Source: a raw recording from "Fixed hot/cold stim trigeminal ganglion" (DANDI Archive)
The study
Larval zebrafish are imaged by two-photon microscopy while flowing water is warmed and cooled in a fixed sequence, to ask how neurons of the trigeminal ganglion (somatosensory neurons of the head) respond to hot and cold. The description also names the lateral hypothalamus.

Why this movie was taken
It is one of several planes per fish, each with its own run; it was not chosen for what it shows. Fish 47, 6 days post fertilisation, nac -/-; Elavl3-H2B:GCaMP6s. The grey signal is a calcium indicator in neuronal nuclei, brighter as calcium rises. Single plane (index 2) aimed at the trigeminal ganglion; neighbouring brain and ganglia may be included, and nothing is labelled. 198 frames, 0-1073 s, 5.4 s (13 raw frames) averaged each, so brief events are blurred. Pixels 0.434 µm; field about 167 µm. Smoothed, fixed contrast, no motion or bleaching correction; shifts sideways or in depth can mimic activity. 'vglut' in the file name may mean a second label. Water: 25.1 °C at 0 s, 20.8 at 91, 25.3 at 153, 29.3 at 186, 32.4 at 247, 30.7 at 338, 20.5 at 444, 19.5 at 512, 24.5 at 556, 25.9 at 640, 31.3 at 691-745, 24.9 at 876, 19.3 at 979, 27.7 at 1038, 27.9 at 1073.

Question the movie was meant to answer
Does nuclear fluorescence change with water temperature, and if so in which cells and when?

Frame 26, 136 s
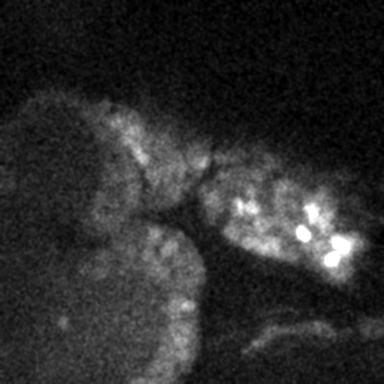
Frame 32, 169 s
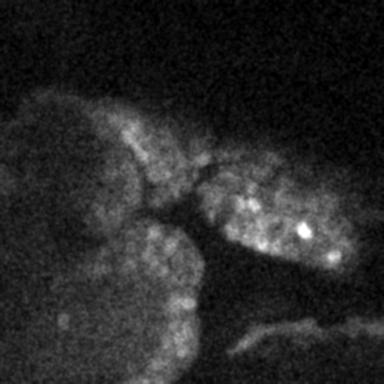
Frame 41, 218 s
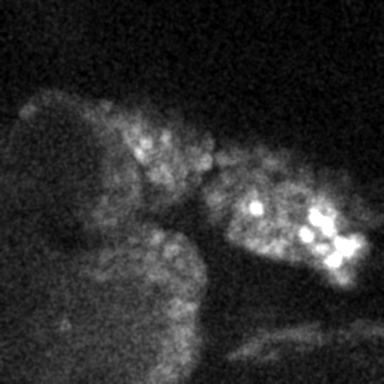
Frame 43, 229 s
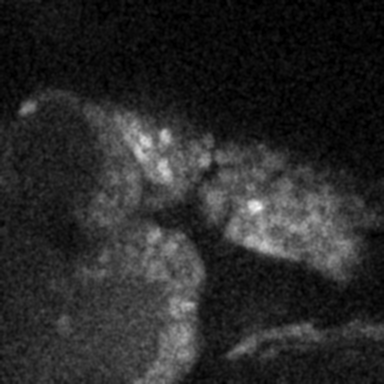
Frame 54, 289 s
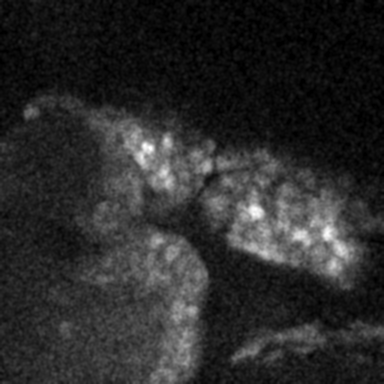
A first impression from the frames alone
The cooling-linked wedge neuron may report the direction of temperature change rather than cold. Seen: a nucleus here becomes bright at about 343 and 773 s, when the water is still near 30 °C but has begun to fall. It is dark soon after the direction reverses: gone by 114 s (minimum near 91 s), dimmer from 534 s (minimum near 512 s) and fading from 986 s (minimum near 979 s). Earlier notes called it cooling- or cold-linked; onset while the water is hot and offset at the reversal suggest a signal for falling temperature. It flickers, and it stays bright while water falls only slowly from 20.5 to 19.5 °C, so it is not proportional to rate. Known: some thermosensory neurons in other systems respond to rate of change. Temperature-linked depth drift is the main alternative.

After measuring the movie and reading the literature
One fish nerve cell quiets after warming
In one young zebrafish, one flickering nerve cell beside the brain was dim after 8 of 9 warming spells and bright in 10 of 11 cooling spells and on both hot plateaus, so it follows recent temperature history better than temperature itself, but the tissue also moved with the heating and that may explain part of it.

The limits come first. This is one nucleus in one fish, and the tissue moves with the heating. When warming frames are compared with cooling frames of the same sideways shift, depth, focus and brain brightness, the difference disappears at the strict setting (2 units, 29 frames). The picture immediately round the cell also differs when the cell is dark (0.79 v 0.89). So the direction of temperature change, as proposed, is not shown independently of movement.

What is seen is still distinctive. The nucleus was dim after 8 of 9 warming spans and bright in 10 of 11 cooling spans and on both flat hot plateaus (threshold set afterwards). At 23-31 °C it averages 103-126 units in cooling and 21-41 in warming, but the gap is small at 19-21 °C (133 v 123) and above 31 °C (98 v 73). Temperature alone predicts nothing; temperature minus its own 20-30 s average predicts 0.45 in cross-validation, and 0.54 and 0.35 from one half of the recording to the other, where movement terms fail (-0.01, -0.10).

The first reader's switch is therefore too strong. The cell is already active before cooling begins and brightens further (116 to 168, 86 to 155), outlasts the reversals by 10-45 s, bursts at 163 and 615-637 s during warming, and stays dark in the 1038-1061 s cooling. An ongoing, flickering cell that recent warming suppresses describes it better. That reading also explains why the direction test failed: many matched cooling frames came from spells when the cell was weak or off. Compared by recent history instead, matched frames differ by 68-183 units, though only 5-32 of 67 could be matched. This explanation came after the result.

Averaging 5.4 s per frame blurs bursts and cannot reverse their sign. The single-plane projection is the real danger: a cell leaving the plane looks silent. The display ceiling clips 30 frames, which understates peaks. Registration and demixing did not create the effect.

Similar nuclei appear in 2 of 5 other movies, and in fish 53 the plane shifts as the cell vanishes. The cell's type, firing and mechanism are untested.

The nearest opened paper, PMC4591370, describes mouse corneal cold endings that fire at rest, increase on cooling, fall silent on warming and recover; PMC7272120 shows warming-suppressed fibres in mouse skin. What remains new is one possible fish example. Volumetric imaging with long holds, and ramps in both directions at constant flow, would decide it.

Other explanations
1. Drift or local tilt as main cause, 28%. For: shift follows dT/dt (r 0.64); brain mean follows the same regressor (r -0.87); shift alone gives cv R2 0.33; the sign effect vanishes under strict matching; local picture changes when dark; in the 0.5-2 pixel shift bin cooling 49 v warming 47. Against: motion terms do not predict across halves (-0.01, -0.10) while the adapting term does (0.54, 0.35); fast flicker; the matched adapting contrast.

2. Pure sign-of-change detector, 8%. For: cooling sign cv R2 0.27. Against: active on both flat hot plateaus, late offsets, null matched test.

3. Spontaneous burster modulated by movement, arousal or flow, 12%. For: strong flicker; a cell at 150,162 in index 3 cycles regardless of temperature. Against: the event counts. Behaviour and flow rate are not available.

4. Absolute cold cell with thermal lag, 7%. For: off tens of seconds after reversal. Against: lags up to 60 s give cv R2 at most 0.05; active above 31 °C.

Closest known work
Nearest: PMC4591370 (opened), mouse corneal cold-sensitive endings, recording and model. Same: ongoing, often bursting activity; rise on cooling; silence on warming, then recovery by adaptation; hysteresis. Differs: mouse, spikes, identified endings, TRPM8.

PMC7272120 (opened): mouse C-fibres with ongoing cool-driven firing suppressed by warming. Differs: mouse skin, identified fibres, TRPM8 dependence shown.

PMC4843090 (opened at passages): insect cold receptors excited by cooling and inhibited by warming.

PMC4851551 and PMC10624821 (openings only): Drosophila cooling cells and change-tracking neurons.

Left as new: one possible example in a larval fish, by nuclear calcium, cell type unknown. No zebrafish example was found in ten searches.

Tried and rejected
Temperature, squared, cold-threshold and lagged temperature; sign and rate of change; adaptation times 5-300 s, with 20-30 s the best and so selected on these data. Neighbour contamination. Registration or demixing as the source (raw local maximum gives the same contrast). Depth, shift, focus, brain mean and quiet-nucleus components: none sufficient alone, none negligible. My earlier statement that surroundings are unchanged is withdrawn. The field-wide screen is not used as a count: many dim nuclei share the drift-shaped time course, in fish 53 mostly with the opposite sign, and its second version includes skin and edge pixels and was cut short.

